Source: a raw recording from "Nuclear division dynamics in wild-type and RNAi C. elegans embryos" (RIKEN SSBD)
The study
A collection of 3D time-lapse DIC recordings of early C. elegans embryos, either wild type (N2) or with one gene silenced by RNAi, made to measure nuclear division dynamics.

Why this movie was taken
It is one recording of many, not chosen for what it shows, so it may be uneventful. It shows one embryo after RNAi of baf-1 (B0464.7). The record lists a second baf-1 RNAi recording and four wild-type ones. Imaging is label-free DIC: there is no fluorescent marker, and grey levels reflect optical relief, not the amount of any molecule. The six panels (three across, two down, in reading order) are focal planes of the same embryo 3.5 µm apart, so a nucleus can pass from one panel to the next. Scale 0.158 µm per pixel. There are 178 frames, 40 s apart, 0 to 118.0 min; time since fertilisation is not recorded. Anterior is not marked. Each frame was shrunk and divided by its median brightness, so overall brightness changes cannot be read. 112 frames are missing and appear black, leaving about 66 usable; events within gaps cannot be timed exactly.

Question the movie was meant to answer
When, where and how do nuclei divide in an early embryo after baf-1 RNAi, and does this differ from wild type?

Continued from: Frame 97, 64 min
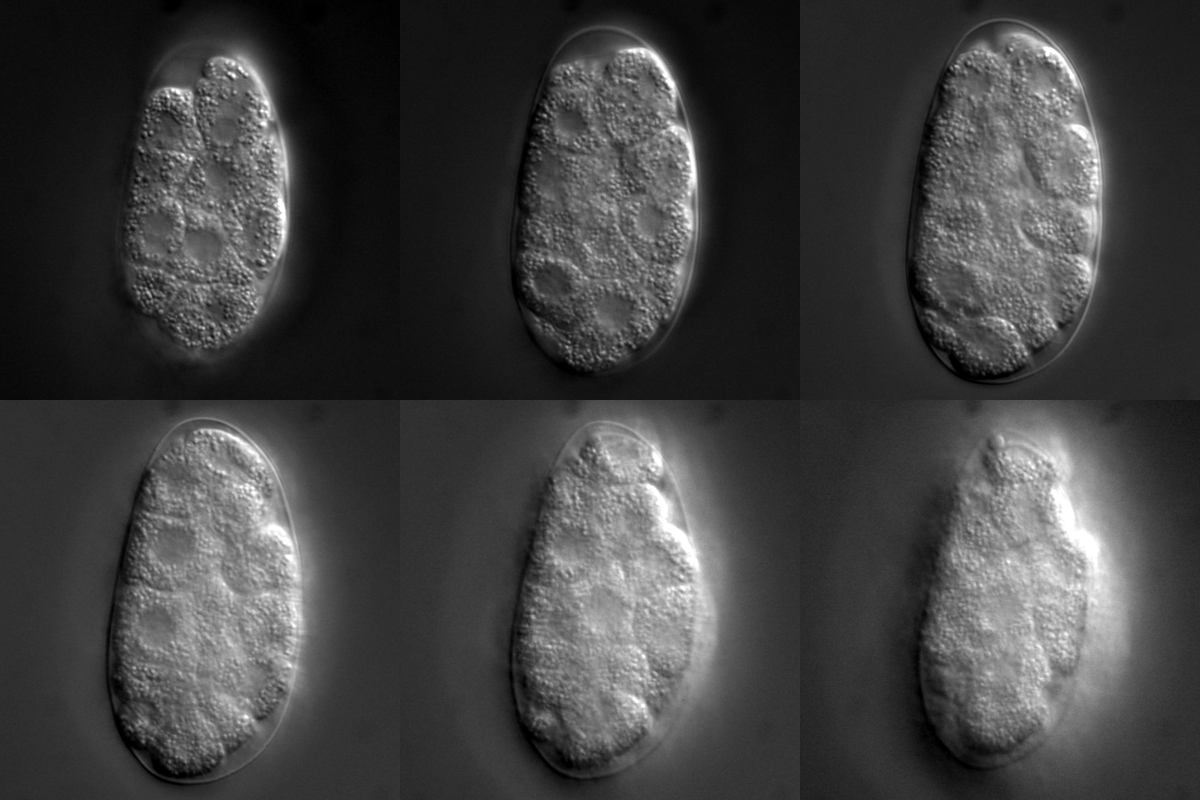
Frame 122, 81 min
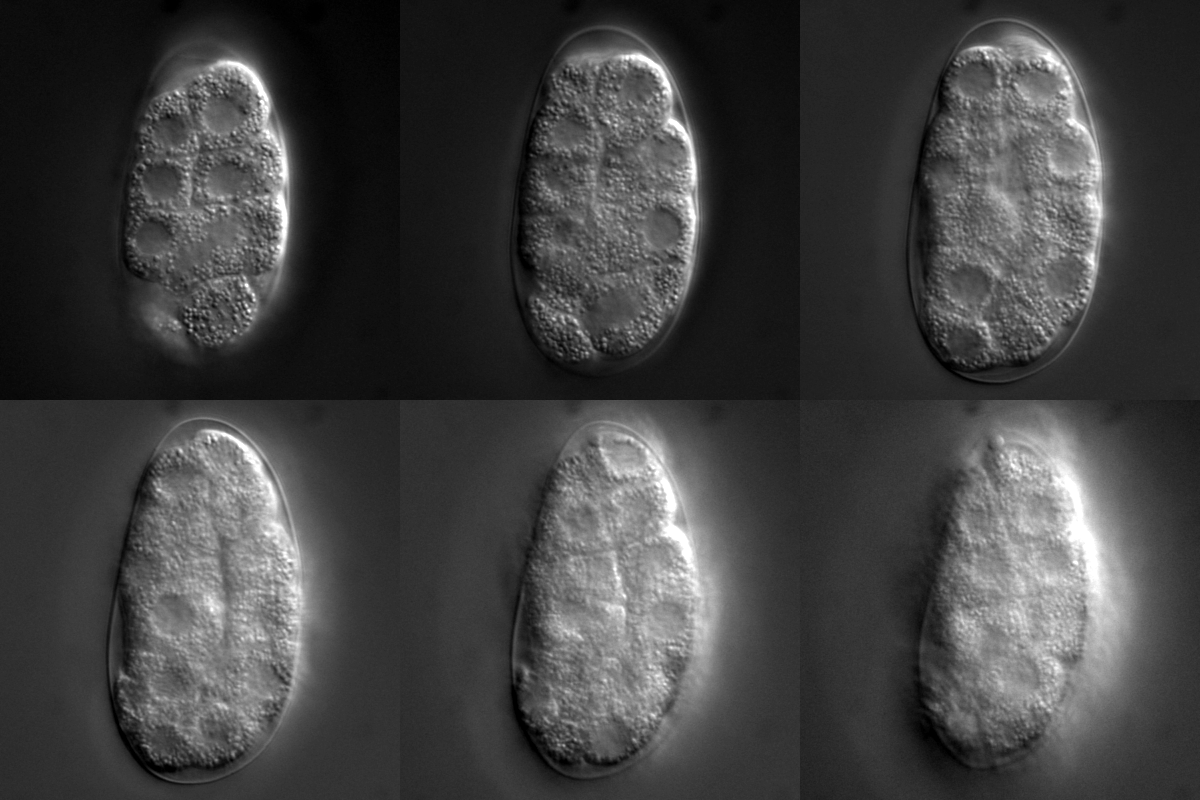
The AB cells have completed interphase reassembly after their fourth division. The small, soft patches of 64 min are larger, mostly rounded nuclei by 70–81 min, one per visible cell in roughly paired rows. They show no gross lobing or fragmentation, so severe baf-1 loss of envelope rebuilding again looks unlikely, although DIC cannot show chromatin bridges.

P3 has probably divided soon after its clear area elongated at 64 min: from 67 min the cell at the posterior tip is smaller with a smaller nucleus, and a new small cell lies beside it on the flank, possibly the P4 and D pair.

Two neighbouring cells on the posterior flank, where E lay before it divided, keep the largest crisp nuclei of the deeper planes. These are presumably Ea and Ep. Their nuclei shift 2–3 µm inward between 67 and 81 min. In other work these cells are the first to ingress, at the 26-cell stage (PMC4152275), so gastrulation may be starting, though a last trace of roll could contribute.

A new mitotic wave is starting. Between 78 and 81 min, a mid-embryo nucleus at the near face becomes a broad, oblique clear area, and a posterior near-face cell, probably a C daughter, loses its nuclear outline. Cells also meet along a straight midline with a narrow deeper cleft, probably a separated contact or a small blastocoel. Near-face nuclei hardly shift after 78 min, so the roll has largely stopped.

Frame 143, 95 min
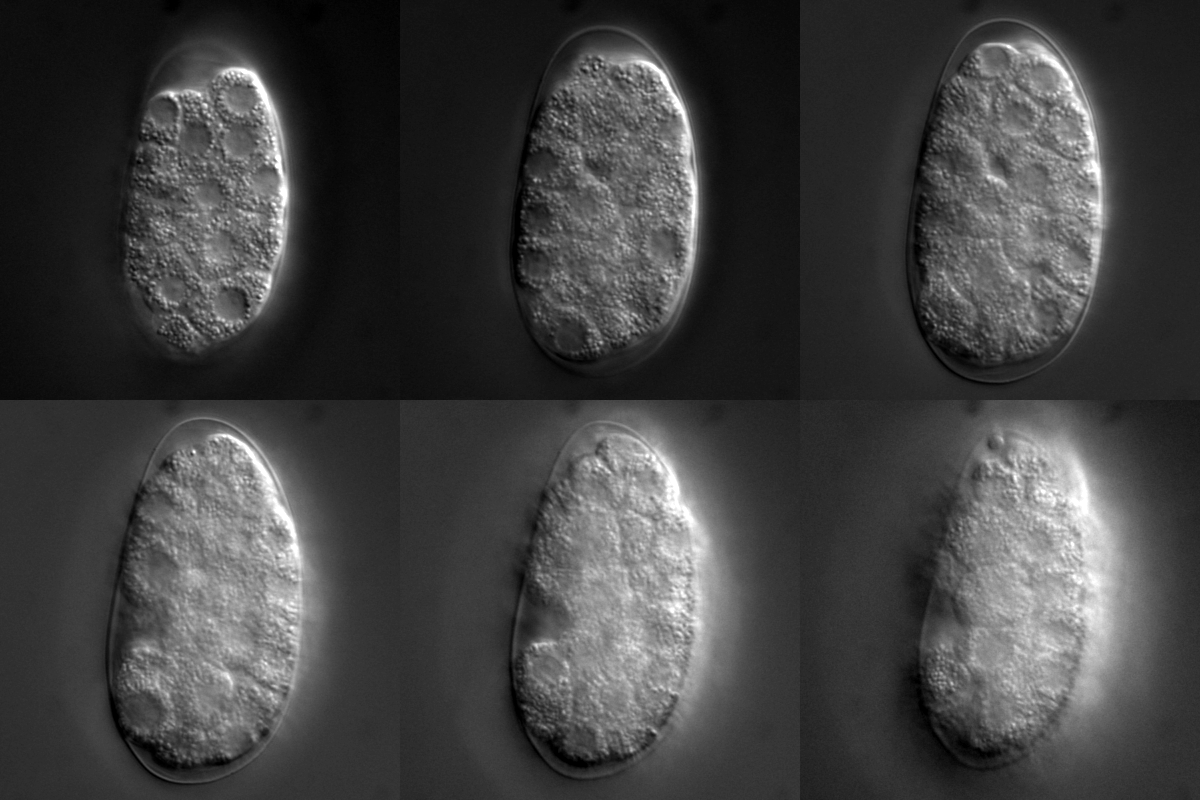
Gastrulation is under way: the two presumed E daughters move into the embryo while the AB lineage goes through its fifth division, taking the embryo to roughly 40–50 cells. From 81 to 91 min the two large Ea and Ep nuclei shift another 3.5 µm inward, and the anterior one rises a plane, until both lie near the central axis. An indentation opens on the flank they are leaving by 87 min and persists at 95 min. In other embryos Ea and Ep internalise by myosin-driven apical constriction (PMC10081768), but DIC cannot show myosin here. Their nuclei stay bounded while the surrounding AB nuclei break down, then lose their outlines between 91 and 95 min, about 40 minutes after E's own breakdown; that matches the prolonged 40–42 minute cycle of Ea and Ep (PMC4152275). Wild-type E daughters in the same study move inward and enter mitosis at a similar point.

The posterior near-face cell finishes first, split by a cleft at 82 min, while most AB nuclei remain bounded to 84 min. By 87 min many AB nuclei have lost their outlines, and by 90 min smaller, more numerous cells and nuclei replace the paired rows. Entry falls roughly 23–28 minutes after the previous round, longer than before but close to the wild-type step.

By 95 min many nuclei are again smooth, rounded discs. Repeated reassembly without gross lobing argues for partial or functionally mild baf-1 depletion, though DIC cannot exclude bridges. The straight midline and its deep cleft are gone by 90 min, and a small crevice opens mid-embryo.

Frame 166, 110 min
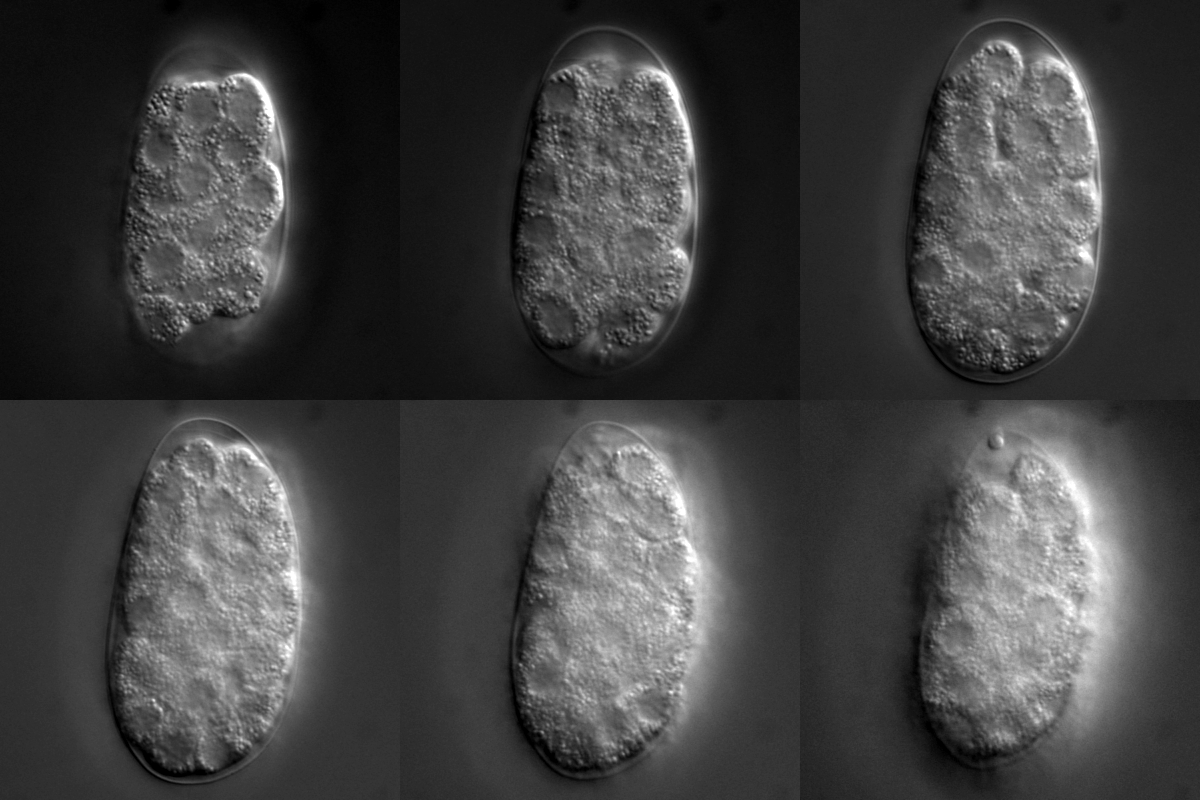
Most surface cells are probably late in interphase before their next division, while the embryo's cell contacts rearrange. Nuclei at the near face stay large, rounded and granule-free through 101, 105 and 110 min, and no more densely packed than at 95 min, so I see no sign that a sixth AB round has begun there. By 110 min a few central nuclei have broad, soft edges and flank cells bulge outward, possibly an approach to mitosis, but no spindle is clear.

By 97 min the flank indentation left by the ingressing E daughters is shallower beside a rounded cell, and by 110 min it has gone. Neighbouring cells probably close over the internalised pair, the normal next step of gastrulation, although post-mitotic reshaping could help. The mid-embryo crevice has given way to a longitudinal cleft between anterior cells, perhaps a separated contact or small blastocoel. Cells also withdraw from the polar body, and a notch opens posteriorly.

The clearer nuclei remain single and unlobed, again with no gross baf-1 defect; divisions in deep cells could still be missed.

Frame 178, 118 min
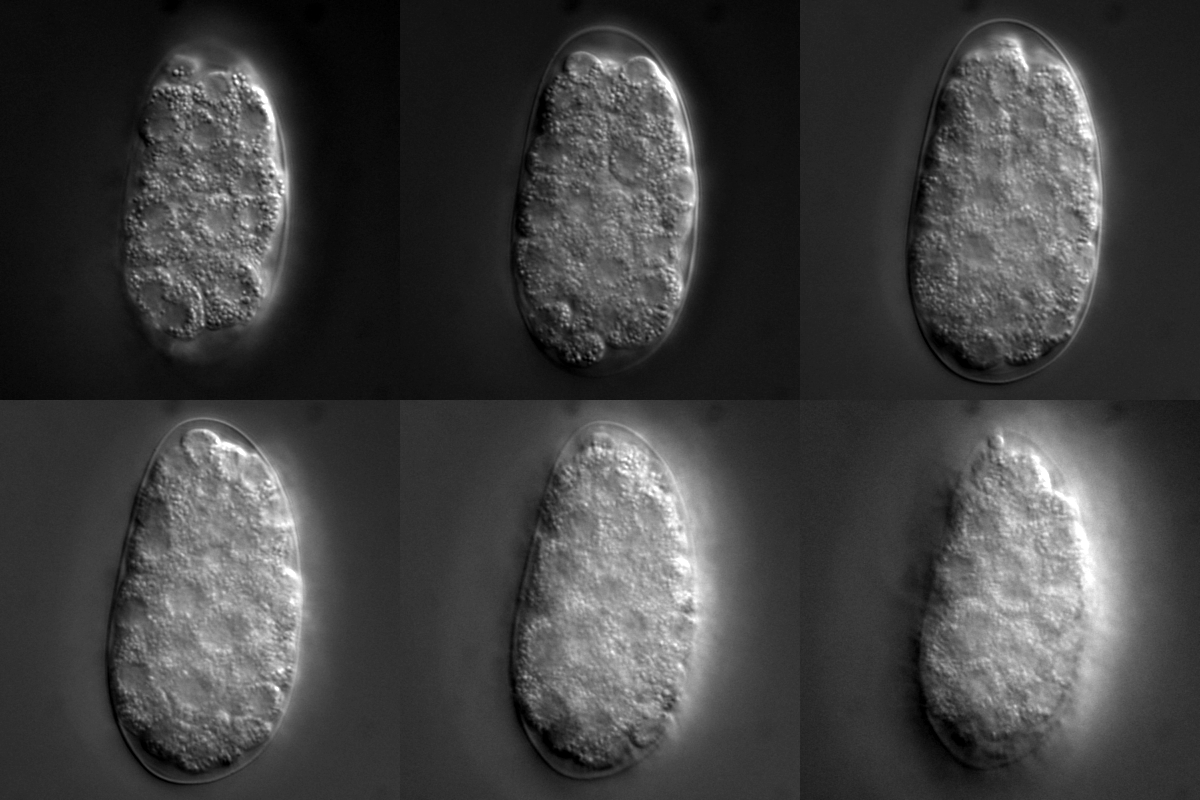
Most of the AB lineage has now gone through its sixth division, taking the embryo to roughly 80–100 cells. The large surface nuclei of 110 min lose their outlines by 113 min, consistent with envelope breakdown. By 115 min, smaller cells with compact clear patches replace them, and by 118 min many patches are rounder, probably rebuilding nuclei. Anaphase is largely unresolved. Entry some 25 minutes after the previous round is like the 25–26 minutes of wild-type recordings from the same study.

Lineages still cycle independently: a rounded nucleus deep in the posterior half stays bounded throughout, while a flank cell beside it loses its round nucleus and shows an elongated clear area at 115 min, probably a mitotic spindle.

The longitudinal anterior cleft closes by 113 min, anterior cells push back to the polar body, and a small cell bulges at the posterior tip. Mitotic rounding and repacking could explain all three; I cannot trace a further ingressing cell among these small ones.

The recording ends with repeated division, wild-type-like timing and no gross nuclear defect, so this baf-1 knockdown is probably partial or mild, though bridges and small fragments remain untestable.

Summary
The zygote builds a spindle between centrosomes aligned by pronuclear rotation, and PAR polarity and cell contacts then set the size, timing and axis of later divisions. The pronuclei, apposed at 0 min, lose their boundaries by 2 min; the furrow is cutting in at 5.3 min and AB and P1 are separate by 7 min. AB divides at about 16–19 min and P1 at 19–21 min, giving a four-cell embryo whose bounded nuclei are clear at 26 min. ABa and ABp divide at about 29–33 min, EMS by 36 min, and P2 by 39 min, placing a small P3 at the posterior tip. Later AB rounds fall near 44–49, 61–64, 84–89 and 111–115 min, while MS and E (51–53 min) and C (53–59 min) lag. The embryo also rolls inside its shell, fastest at 41–42 min and slowly until about 78 min. Gastrulation then begins: two large bounded nuclei, presumably Ea and Ep, move about 6 µm from the flank to the central axis by 91 min and enter mitosis by 95 min, and the indentation they leave closes by 110 min. By 118 min the embryo holds roughly 80–100 cells, most with single, rounded, granule-free nuclei.

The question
The movie answers this partly. Timing and place are clear to eight cells: AB leads P1, the ABa/ABp pair leads EMS, and P2 follows, with unequal P1 and P2 divisions (7–40 min). Later lineage assignments are less certain, and many anaphases fall in gaps. Against two wild-type recordings of the same study, AB timing does not differ visibly: successive entries into mitosis are about 14, 15, 17, 25 and 26 minutes apart here and about 12, 16, 16, 23 and 25 in wild type, within the uncertainty of the gaps. In the one wild-type embryo measured, nuclear diameters at matched stages, the closeness of the first daughter nuclei to the cleavage plane, and the inward movement of the E daughters are also alike. Nuclei swell as bounded, granule-excluding bodies without gross lobing. The expected baf-1 defect was therefore not visible; depletion may be partial, and DIC cannot reveal chromatin bridges or small fragments. One embryo cannot exclude a small difference.

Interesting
1. The embryo rolls about its long axis (37–47 min, then slowly) while the small body at the anterior shell stays put. Two wild-type embryos roll in the same way (about 33–42 min), so this is normal under this mounting and not a baf-1 effect. Its cause is uncertain: chiral cortical flow in the dividing AB cells (PMC7394549) or passive slippage could drive it. Tracking cortical myosin with and without mounting compression would separate these.

2. AB's mitotic entries are 14–17 minutes apart for the first rounds, then step up to about 25 minutes between the 61 and 84–87 min rounds. Wild type shows the same step, so it belongs to the normal programme. A falling cytoplasm-to-DNA ratio or diluted cell-cycle regulators could explain it; histone–GFP lineage tracing with altered embryo size or checkpoint loss would test it.

3. The presumed Ea and Ep nuclei stay bounded through AB's fifth mitosis and break down about 40 minutes after E's, the known prolonged E-daughter cycle (PMC4152275), while the cells move inside. This suggests that P2-to-EMS signalling and endoderm specification survive baf-1 RNAi. I am fairly sure of the movement, less of the names. An endoderm reporter would confirm them.

4. The ABa–ABp border shifts oppositely at the two faces at 31 min, resembling chiral skew that establishes left–right asymmetry. I am moderately sure of the offset but not its handedness. Cortical-flow imaging in orientation-marked embryos, with actomyosin perturbed, would test it.

